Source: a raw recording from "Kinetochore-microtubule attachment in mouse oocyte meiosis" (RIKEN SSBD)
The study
The authors ask how the stability of kinetochore-microtubule attachments is regulated in space and time during meiosis I in mouse oocytes, examining Aurora B/C kinase, PP2A-B56 phosphatase and the stretching of bivalents (paired homologous chromosomes).

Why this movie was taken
It belongs to a set of live oocytes expressing mNeonGreen-Nsl1, PP2A-B56ε-mNeonGreen or PP2A-B56ε-mNeonGreen-Nsl1. Nsl1 is a kinetochore protein, so fusing B56ε to it is presumably meant to place B56ε at kinetochores. Which construct this oocyte had is not recorded; the file name lists only the two Nsl1 fusions. Left panel: confocal fluorescence, maximum projection of 17 planes 1.5 µm apart; green is the fusion, magenta is H2B-mCherry (chromosomes). Right panel: transmitted light, middle plane only. 0.068 µm per pixel, 30 µm field. 60 frames about 15.1 min apart, 0 to 891.4 min; the stage at time 0 is not recorded. One frame is missing (black). Whole-field jumps are probably microscope re-centring. Images are smoothed, with gamma 0.8 and fixed contrast per channel; a weak channel may show mostly background, and bleaching is uncorrected. Projection hides depth, and the long interval can miss fast events.

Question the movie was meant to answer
How do chromosome arrangement and the level and location of the green fusion change over time in this oocyte?

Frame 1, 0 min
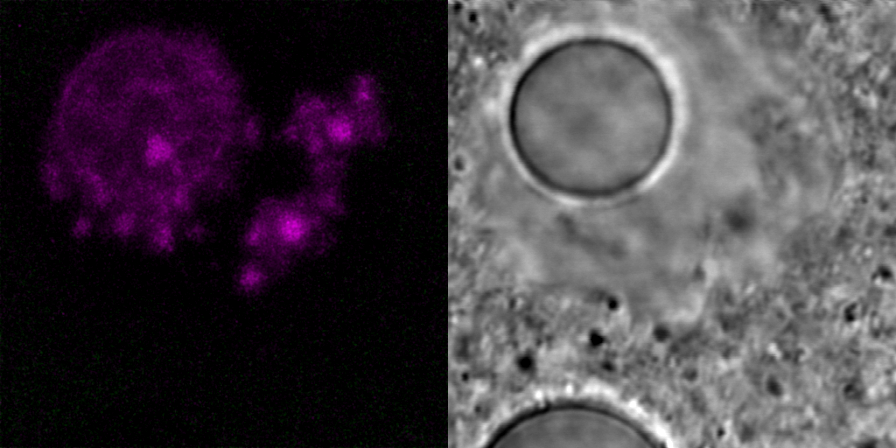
A mouse oocyte carries 20 bivalents, each a pair of homologous chromosomes joined by crossovers. It rests in prophase I inside a large nucleus, the germinal vesicle; after that nucleus breaks down, a spindle assembles without centrioles, and kinetochores must attach the two homologues to opposite poles before anaphase I. Early attachments are often wrong, and Aurora B/C destabilises them by phosphorylating kinetochore proteins. PP2A-B56 opposes this, and stretching of correctly attached bivalents is thought to favour stability. If this oocyte carries B56ε fused to Nsl1, the experiment asks what excess phosphatase at kinetochores does to that balance; if only Nsl1, it is a control; B56ε without Nsl1 is also possible.

The oocyte is still in prophase I. A nucleolus about 11 µm wide sits in smooth, granule-free nucleoplasm, and H2B coats it as a shell, with brighter clumps on and beside it that are probably heterochromatin. No separate bivalents are resolved, so condensation is incomplete. The nuclear rim is indistinct, which may only be a matter of focus. The second sphere, in granular cytoplasm and without H2B, is probably an injected oil droplet. The fusion is a very faint cytoplasmic haze that the nucleus excludes, and no spots mark the chromatin. Three sibling oocytes of this set already carry fusion spots inside the nucleus at this stage, as an Nsl1-anchored protein might; here the protein is either scarcer or not held at centromeres.

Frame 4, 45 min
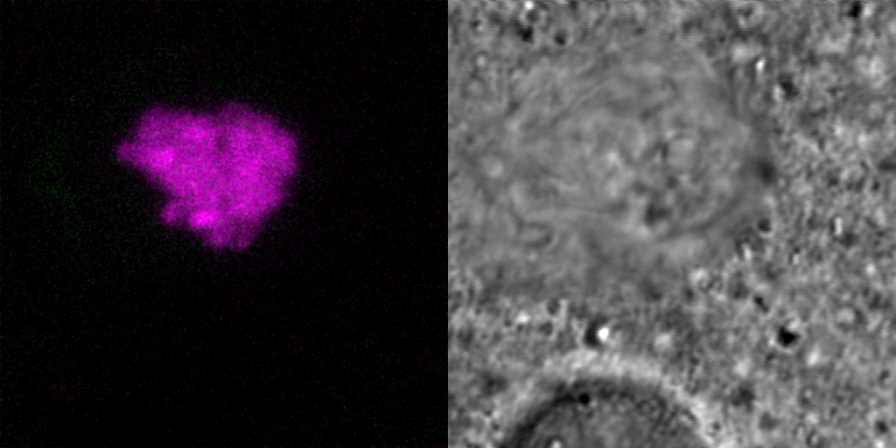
The oocyte has resumed meiosis: germinal vesicle breakdown falls between 30 and 45 min. The nucleus was still intact at 15 min, with a sharp, smooth rim. By 30 min the outlying chromatin has moved in around the nucleolus, which remains whole. By 45 min the nucleolus has disappeared and H2B has collapsed into one dense mass about 12 µm wide. Rising CDK1 activity is known to drive lamina disassembly, nucleolar dissolution and condensation together, which fits this abrupt change. The brighter H2B probably reflects compaction, though more reporter may also be loading.

Individual bivalents are still unresolved. Granular cytoplasm has not yet filled the former nuclear region, where a spindle presumably starts to assemble, although microtubules are unlabelled. With the nuclear barrier gone, the fusion reaches the former nucleus: its faint haze now overlies the chromatin mass, with a weaker patch to one side, and forms no distinct kinetochore spots. Part of the haze on chromatin could be H2B signal leaking between channels.

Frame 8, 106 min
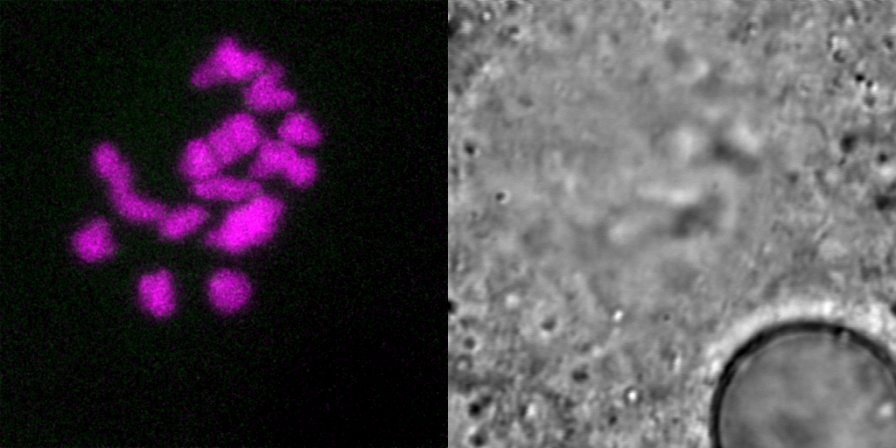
The bivalents have now come apart from one another and spread, about an hour after germinal vesicle breakdown. The chromatin first stayed clumped, tightening to roughly 10 µm by 60 min. Its edge began to loosen at 76 min, and by 91 min it had opened into an arc around a chromosome-free space. By 106 min many bodies are separate, spread over nearly 20 µm, though some still touch or overlap in projection, so all 20 bivalents cannot be counted.

In other mouse oocytes, growing microtubules form a ball and push chromosomes to its surface before a bipolar spindle forms. The central void fits that, with the unlabelled ball probably occupying it, while condensin and chromosome-surface changes help separate the bivalents. There is no metaphase alignment yet.

The granule-poor zone around the chromosomes is not filling in; it has widened since 60 min, although its border is less sharp, as expected if a growing microtubule array keeps organelles out. The fusion now fills this zone as a slightly stronger haze, and from 91 min faint spots stand out on the chromosomes, about 30 by 106 min. They are probably kinetochores, though individually close to noise.

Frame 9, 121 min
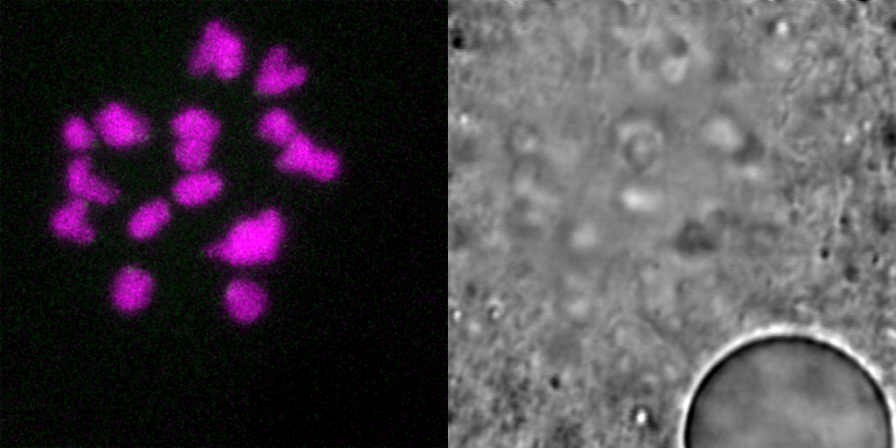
The bivalents are separating further and shortening. The long curved strand and the close-packed central group at 106 min have given way to compact bodies, mostly 2.5–4 µm long, with dark gaps between many of them. Several are V- or heart-shaped, as expected when chiasmata hold two condensed homologues at an angle. Condensin-driven compaction and microtubule forces on the chromosomes probably both contribute. One brighter mass about 5 µm long persists, probably several bivalents still touching or overlapping in depth.

The set has widened to nearly 20 µm in both directions, and the bodies lying centrally could be on the near or far face of a microtubule ball. With no plate, and bivalent axes pointing in many directions, the oocyte shows no sign of a shared spindle axis.

Granules remain excluded around the chromosomes. The fusion spots have become more numerous, about 40 across the set, close to the number of kinetochore sites expected from 20 bivalents with two homologues each. Mouse centromeres lie near chromosome ends, so these are probably kinetochores. Each spot is still faint.

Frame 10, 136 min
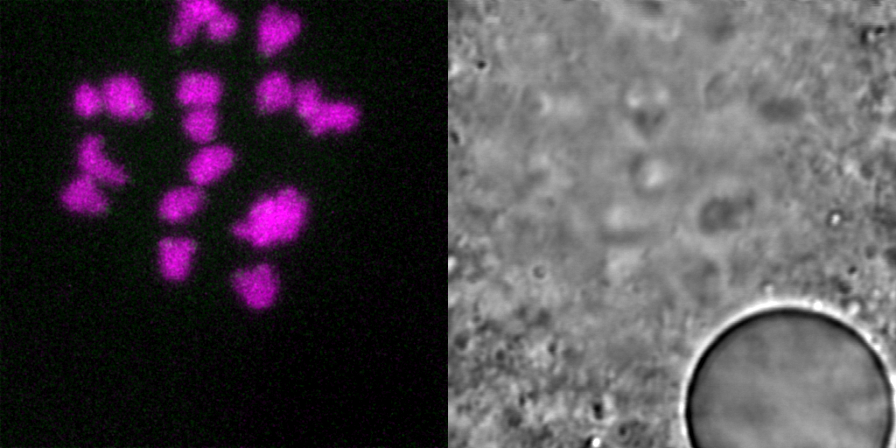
The bivalents are making local moves within an arrangement that largely holds. Measured against the oil droplet, which corrects for a whole-field shift of about 2 µm, most bivalents keep their places. Two on one side of the central space travel about 2–3 µm inward and now form a loose file with three others. Microtubules or motors probably carried them, but projection could make bodies at different depths look lined up, and other bivalents still lie far out on both sides. This is not a metaphase plate, and it does not yet establish a spindle axis.

The central pair is more clearly parted, while the brighter mass remains unresolved.

The fusion spots strengthen at the ends or corners of most bivalents, with about 45 now standing out above the local haze. One recurs at the same edge of the same bivalent as at 121 min, which supports kinetochores. Their strength over the local haze has nearly doubled since 91 min, so the fusion is probably still loading there, though the signal does not identify the construct.

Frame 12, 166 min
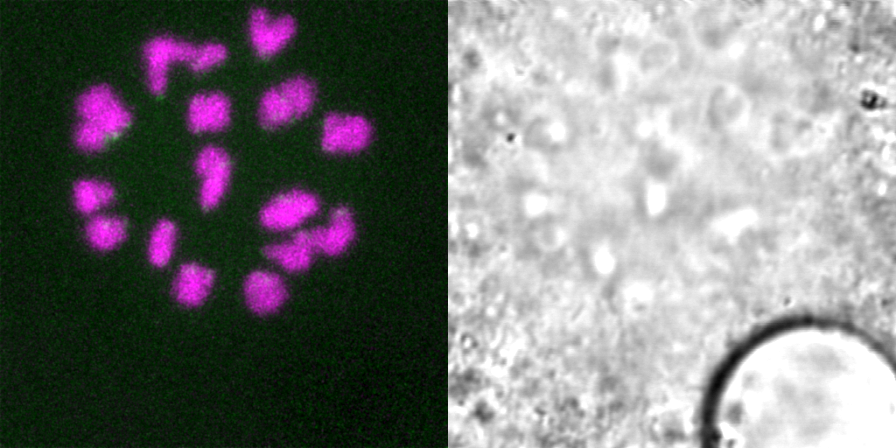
The bivalents are still shifting individually, and the loose file of 136 min has not become a plate. Its two middle members closed up, while the next swung about 3 µm outward, relative to the oil droplet. Most bivalents now form an uneven ring about 20 µm across, with a few inside it. In other mouse oocytes, prometaphase chromosomes gather in a belt around the young spindle; this could be such a belt seen end-on, or simply the microtubule ball's surface flattened by projection.

The bright mass split into two at 151 min and roughly three bodies now, confirming that it was several bivalents. Two others on the opposite side have come to touch or overlap.

Fusion spots mark most bivalents and are clearest on two peripheral ones, both facing the interior, where kinetochores would meet microtubules; the one on the touching pair matches a spot seen at 136 min. The haze jumps as transmitted light brightens, so that step is probably an acquisition change; the spots' strength above the haze has risen more modestly since 136 min and continues their earlier trend.

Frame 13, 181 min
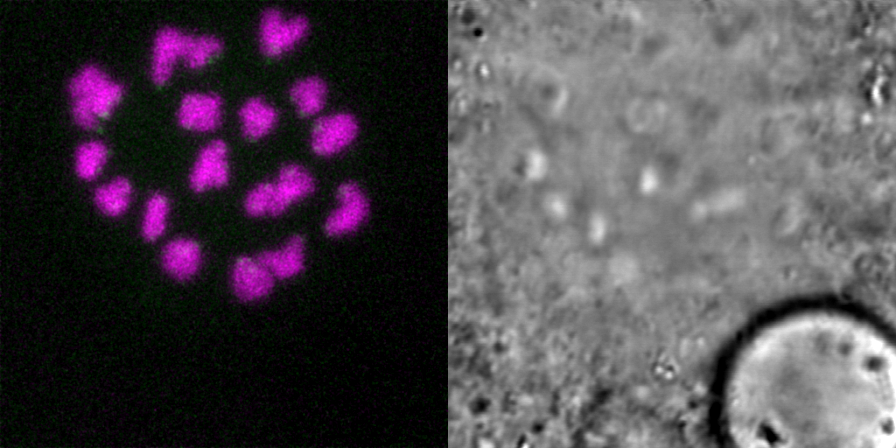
The oocyte remains in prometaphase, with bivalents exchanging neighbours across a set that still spans about 20 µm. One body inside the ring has resolved into two compact bodies about 4 µm apart, probably two bivalents that had overlapped; premature homologue separation is less likely without a plate. Across the ring, a former cluster member now touches a different peripheral bivalent, while a two-lobed body nearby has reached about 5 µm. That could be a bivalent being stretched, but two overlapping in depth would look the same. Such independent moves fit short-lived or lateral microtubule contacts, although microtubules are unlabelled. Yet the more elongated bivalents now lean the same way, more consistently than at any earlier time, a first hint that a spindle axis is forming. Only six or so bodies are long enough to judge, and no belt or plate has emerged.

The fusion's haze fell as transmitted light dimmed, so the jump at 166 min was mostly an acquisition change. The spots did not fall with it: those at the inner edge of the touching pair and at the tip of a V-shaped body recur, and spot strength above the haze is maintained, as expected of protein bound at kinetochores.

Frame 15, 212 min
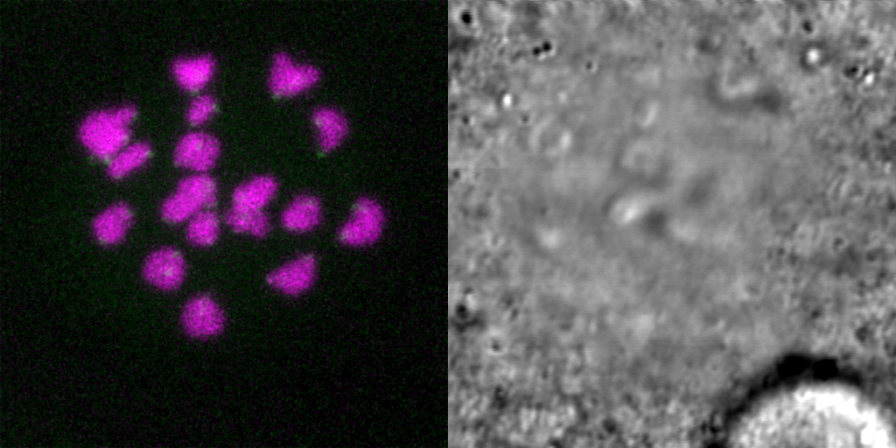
The bivalents are beginning to leave the outer ring for its interior, as expected if microtubules now draw chromosomes inward, although the unlabelled spindle cannot be seen. Little of this happened by 196 min; most falls in the next 15 min, when one side of the ring opened up and about five bodies formed a central file roughly 11 µm long, with a pair beside it. Others remain far out on both sides, so this is at most an early belt. The 136 min file did not last, and depth overlap could mimic one. The common lean of the elongated bivalents is looser than at 181 min but keeps the same direction.

The two-lobed body of 181 min came apart by 196 min into two compact bodies over 4 µm apart, so it was probably two overlapping bivalents, not a stretched one. The touching pair also parted, showing that such contacts are transient.

The fusion spots are no more numerous than before but stronger. One peripheral bivalent carries two, near opposite ends, as expected for the kinetochores of two homologues. This supports kinetochore localisation without identifying the construct.

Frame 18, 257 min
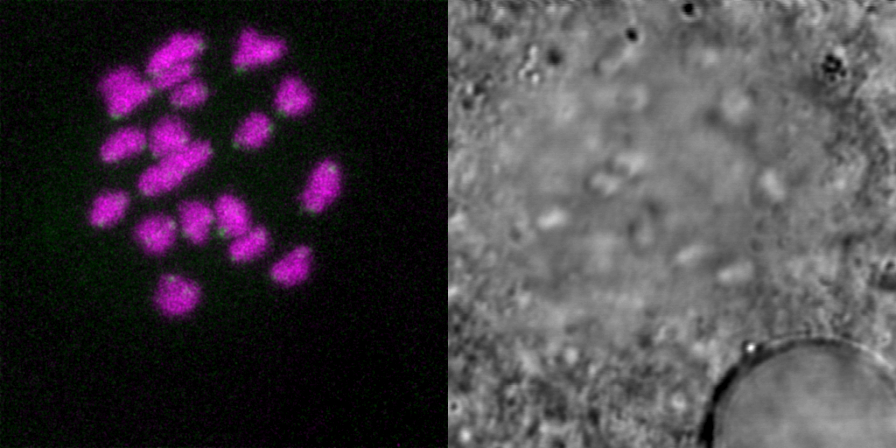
The bivalents now firmly share an axis, good evidence that a bipolar spindle is organising them. The lean first hinted at 181 min loosened through 212 min, then returned across most elongated bivalents at 227 min and has held since, swinging gently as a group, over both the interior and the edges. One V-shaped peripheral bivalent has straightened into a rod about 4 µm long, as expected if its homologues are now pulled toward opposite poles. Several bivalents carry fusion spots at both ends along this axis, which strengthens the kinetochore reading and suggests biorientation, though microtubules are unlabelled and lateral contacts could also align them.

Orientation is ahead of congression: bivalents remain scattered along the axis, with no plate across it. The central file had broken up by 242 min, so the inward move at 212 min was not lasting congression. A central rod about 6 µm long is probably two overlapping bivalents. The fusion spots stand about three times further above the haze than at 106 min, though this does not identify the construct.

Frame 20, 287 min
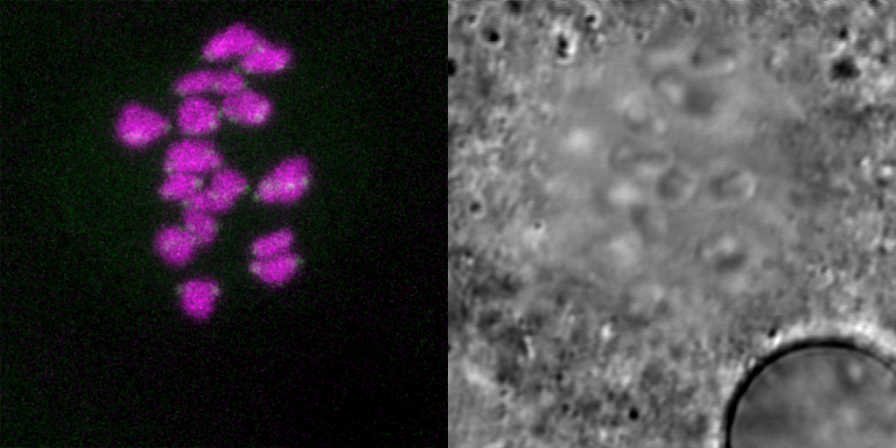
The bivalents are gathering into a belt across the shared axis, so congression is now following the alignment seen at 257 min. At 272 min their long axes turned together to lie flatter and the set began to narrow. By 287 min most bivalents form an uneven band about 7 µm wide and still about 20 µm long, with their axes mostly pointing across it. This is what a bipolar spindle lying roughly parallel to those axes would produce, probably through kinetochore motors, chromosome-arm forces and growing end-on attachment. A spindle tilting relative to the view could contribute to the narrowing.

Congression is incomplete: one bivalent remains outlying on one side, and one single body and a pair on the other. The 6 µm rod is no longer distinct, which favours two overlapping bivalents.

Fusion spots flank several bodies at opposite ends, including the lowest bivalent, whose spots previously sat on one side. That suggests it has reoriented toward biorientation, although attachment itself is unseen.

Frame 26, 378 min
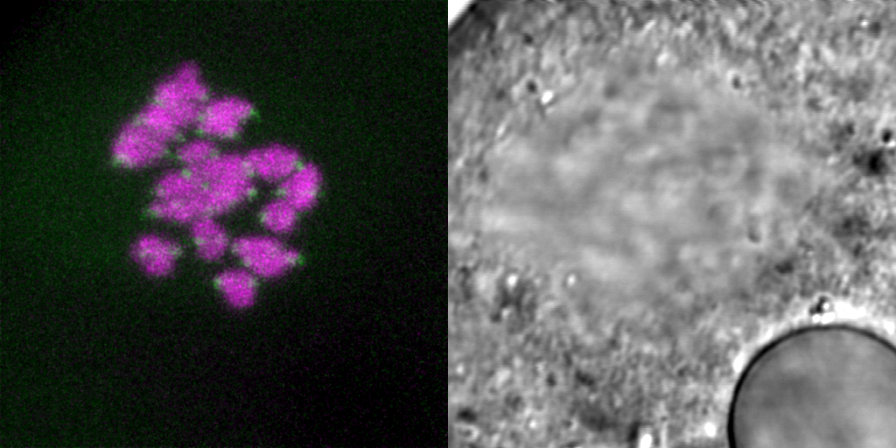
The bivalents keep their alignment with the spindle but do not tighten into a plate, so the belt I saw forming at 287 min was not steady congression. From 302 to 332 min, most elongated bivalents share a slightly tilted axis, yet they stay staggered along it. By 378 min the set has shortened across the axis, from about 20 to 16 µm, but remains about 14 µm wide along it, and some axes diverge. Spindle rotation or tilt could contribute. The granule-poor zone is now elongated along that axis, fitting a bipolar spindle.

Attachments are probably still being exchanged, or pulling forces remain unbalanced. Nearly six hours after germinal vesicle breakdown this is loose but not exceptional: a sibling oocyte had a similarly broad set at this time.

Paired fusion spots at opposite bivalent ends, several protruding beyond the H2B, now make kinetochore localisation convincing. Their strength above the haze was already near its present level at 363 min, under ordinary illumination, and is roughly four times that at 106 min even as H2B dims, so the fusion has probably loaded gradually onto kinetochores. In mouse oocytes BubR1 and PP2A-B56 are known to accumulate there during meiosis I and come to outweigh Aurora B/C [PMC7072534]. Fusion signal has also spread along the chromosome bodies between the paired spots, which H2B leakage cannot explain because H2B is falling.

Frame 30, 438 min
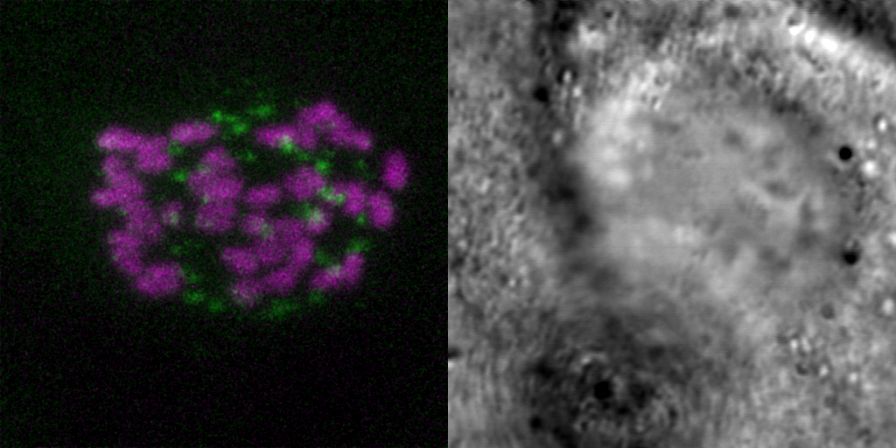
Up to 423 min the bivalents keep making a loose metaphase arrangement: they tighten from about 14 to 11 µm along the spindle axis by 408 min, then spread back to about 14 µm by 423 min. Paired fusion spots still mark opposite ends of several bivalents, so orientation persists while congression remains unstable, probably because pulling forces or attachments are unbalanced.

By 438 min the oocyte has probably entered anaphase I: roughly 30 smaller H2B bodies fill about 20 by 14 µm, more than 20 intact bivalents can readily explain, so homologues are separating about 6.5 h after germinal vesicle breakdown. The oil droplet has gone out of focus and the cell edge has moved, but total H2B signal stays near its earlier value, as expected if the same chromosomes are now seen from a changed angle. Two clean sets are not yet visible, probably because the spindle is viewed obliquely.

The fusion is leaving the kinetochores. Its brightest clusters now sit off the chromatin, in a loose ring through the middle of the set. A sibling oocyte shows similar off-chromatin clusters between homologue sets that have just parted, so these are probably a forming midzone rather than a sign of disordered segregation.

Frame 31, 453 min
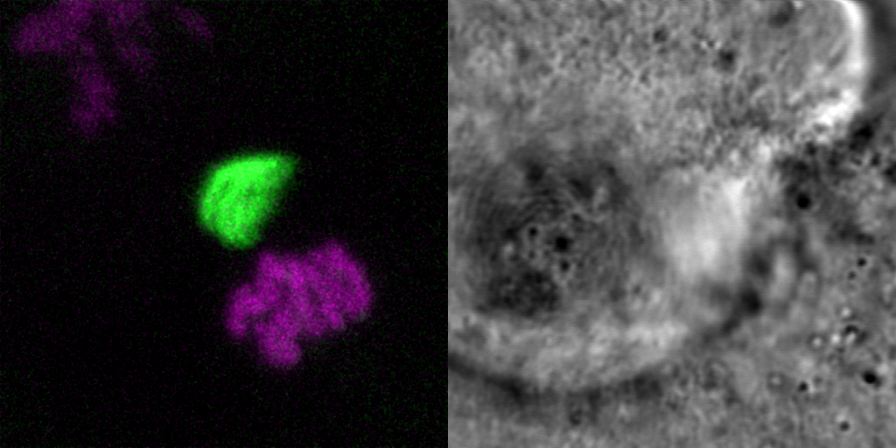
The oocyte has completed the separating movement of anaphase I: H2B now forms two masses with centres at least 20 µm apart, one cut off by the field edge. The visible gap contains no clear H2B body, so no lagging chromosomes appear there. The nearer mass has contracted to about 10 µm and has granular cytoplasm beyond it. A curved cell boundary runs between it and the other set, and its notch lies beside the midzone, so this is probably the cleavage furrow, with the set inside the curve destined for the polar body and the nearer one for the egg.

The fusion has concentrated between the masses in an intense, faintly streaked body about 6 µm across, probably the bundled central spindle. It reaches the top of the display range, so it is at least about three times brighter than the kinetochores were before anaphase. In somatic cells B56 binds the central-spindle kinesin KIF4A, which could draw PP2A-B56 to the midzone once BubR1 is gone [PMC12357305]. This favours a B56ε-containing construct over Nsl1 alone: two sibling oocytes develop the same midzone body, while a third shows no fusion between its sets just after they part. The constructs of those siblings are not recorded either.

The off-chromatin clusters of 438 min were therefore probably an early stage of this midzone.

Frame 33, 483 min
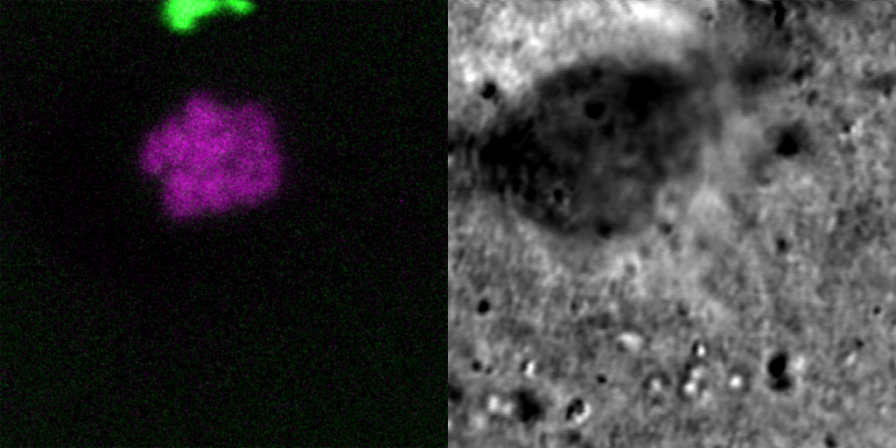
The chromosome set still in view has drawn away from the midzone and stayed condensed, as expected when a mouse oocyte goes from anaphase I toward meiosis II without rebuilding a nucleus. By 468 min its H2B has packed into a flat-sided block about 9 by 6 µm, with roughly 7 µm separating it from the fusion-bearing body it almost touched before. By 483 min the set is rounder, about 10 by 9 µm, and the gap is about 4 µm. Rotation could explain both changes, or early meiosis II microtubules may be loosening the set, but single chromosomes are unresolved.

Granular cytoplasm extends far beyond this set, so it probably belongs to the egg. Its total H2B is about half that of the chromosomes before anaphase, as expected of one of two equal sets. The other set has left the field.

The fusion remains strong at the midzone, now two-lobed where visible, perhaps reflecting furrow-driven remodelling, but the field edge cuts it off. The set itself carries only a diffuse haze, without kinetochore spots, so kinetochores have lost most of their fusion.

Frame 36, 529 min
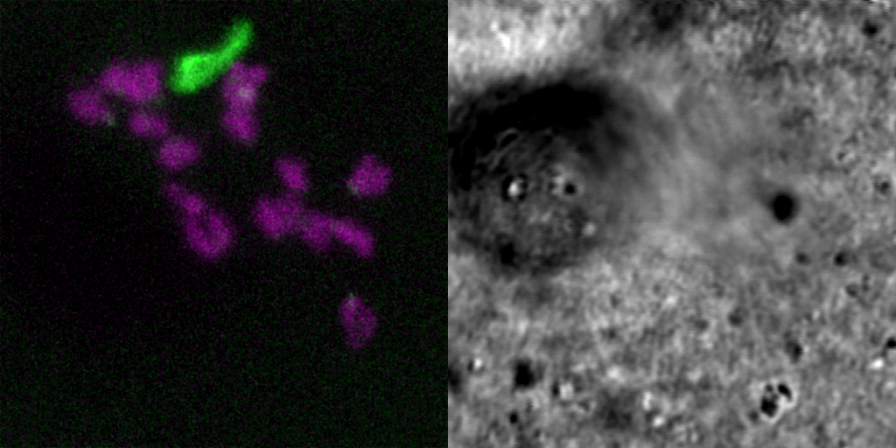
The egg's chromosome set, if that is what stayed in view, is breaking up into separate chromosomes, so the oocyte is probably entering prometaphase II. By 499 min short bodies protrude from the side facing away from the midzone; by 514 min discrete bodies span about 15 µm, and by 529 min about 20 µm. They should be dyads, each a homologue with two sister chromatids, though overlap prevents counting 20. They stay compact, so the loosening at 483 min was probably the start of this dispersal rather than decondensation or rotation alone. Newly growing microtubules may push them apart, which the granule-poor area among them fits; no plate or shared axis appears, so a bipolar meiosis II spindle is not yet evident.

The fusion still concentrates in the midzone remnant, now a tapered rod about 7 µm long, probably compacted by the furrow. Dyads appear on both sides of it, perhaps only in projection. Faint fusion spots reappear on several dyads, including one end of the outermost, suggesting kinetochore signal is returning.

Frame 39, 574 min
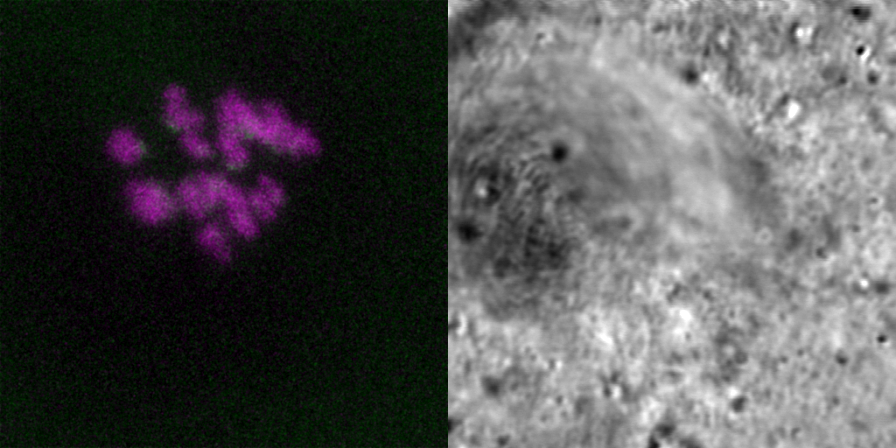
The egg's chromosomes scatter further and then gather again, so meiosis II is still in prometaphase. At 544 min they span more than 23 µm and reach the field edge. By 559 min the whole visible set covers about 21 by 15 µm, and by 574 min only about 14 by 12 µm, most of the contraction falling in the last interval. A meiosis II spindle probably now draws the dyads inward, and the streaky, granule-poor zone around them fits one, but microtubules are unlabelled and a change in viewing angle could shorten the set. Two loose groups with a gap between them are not a plate.

The midzone remnant is gone from view. At 544 min it could lie outside the field, but later its absence beside the dyads suggests that they parted from it or that it disassembled, and its closeness at 529 min may have been partly projection.

Faint fusion spots persist at dyad edges, several facing the interior, as kinetochores contacting spindle microtubules would. They remain far weaker than the midzone signal was.

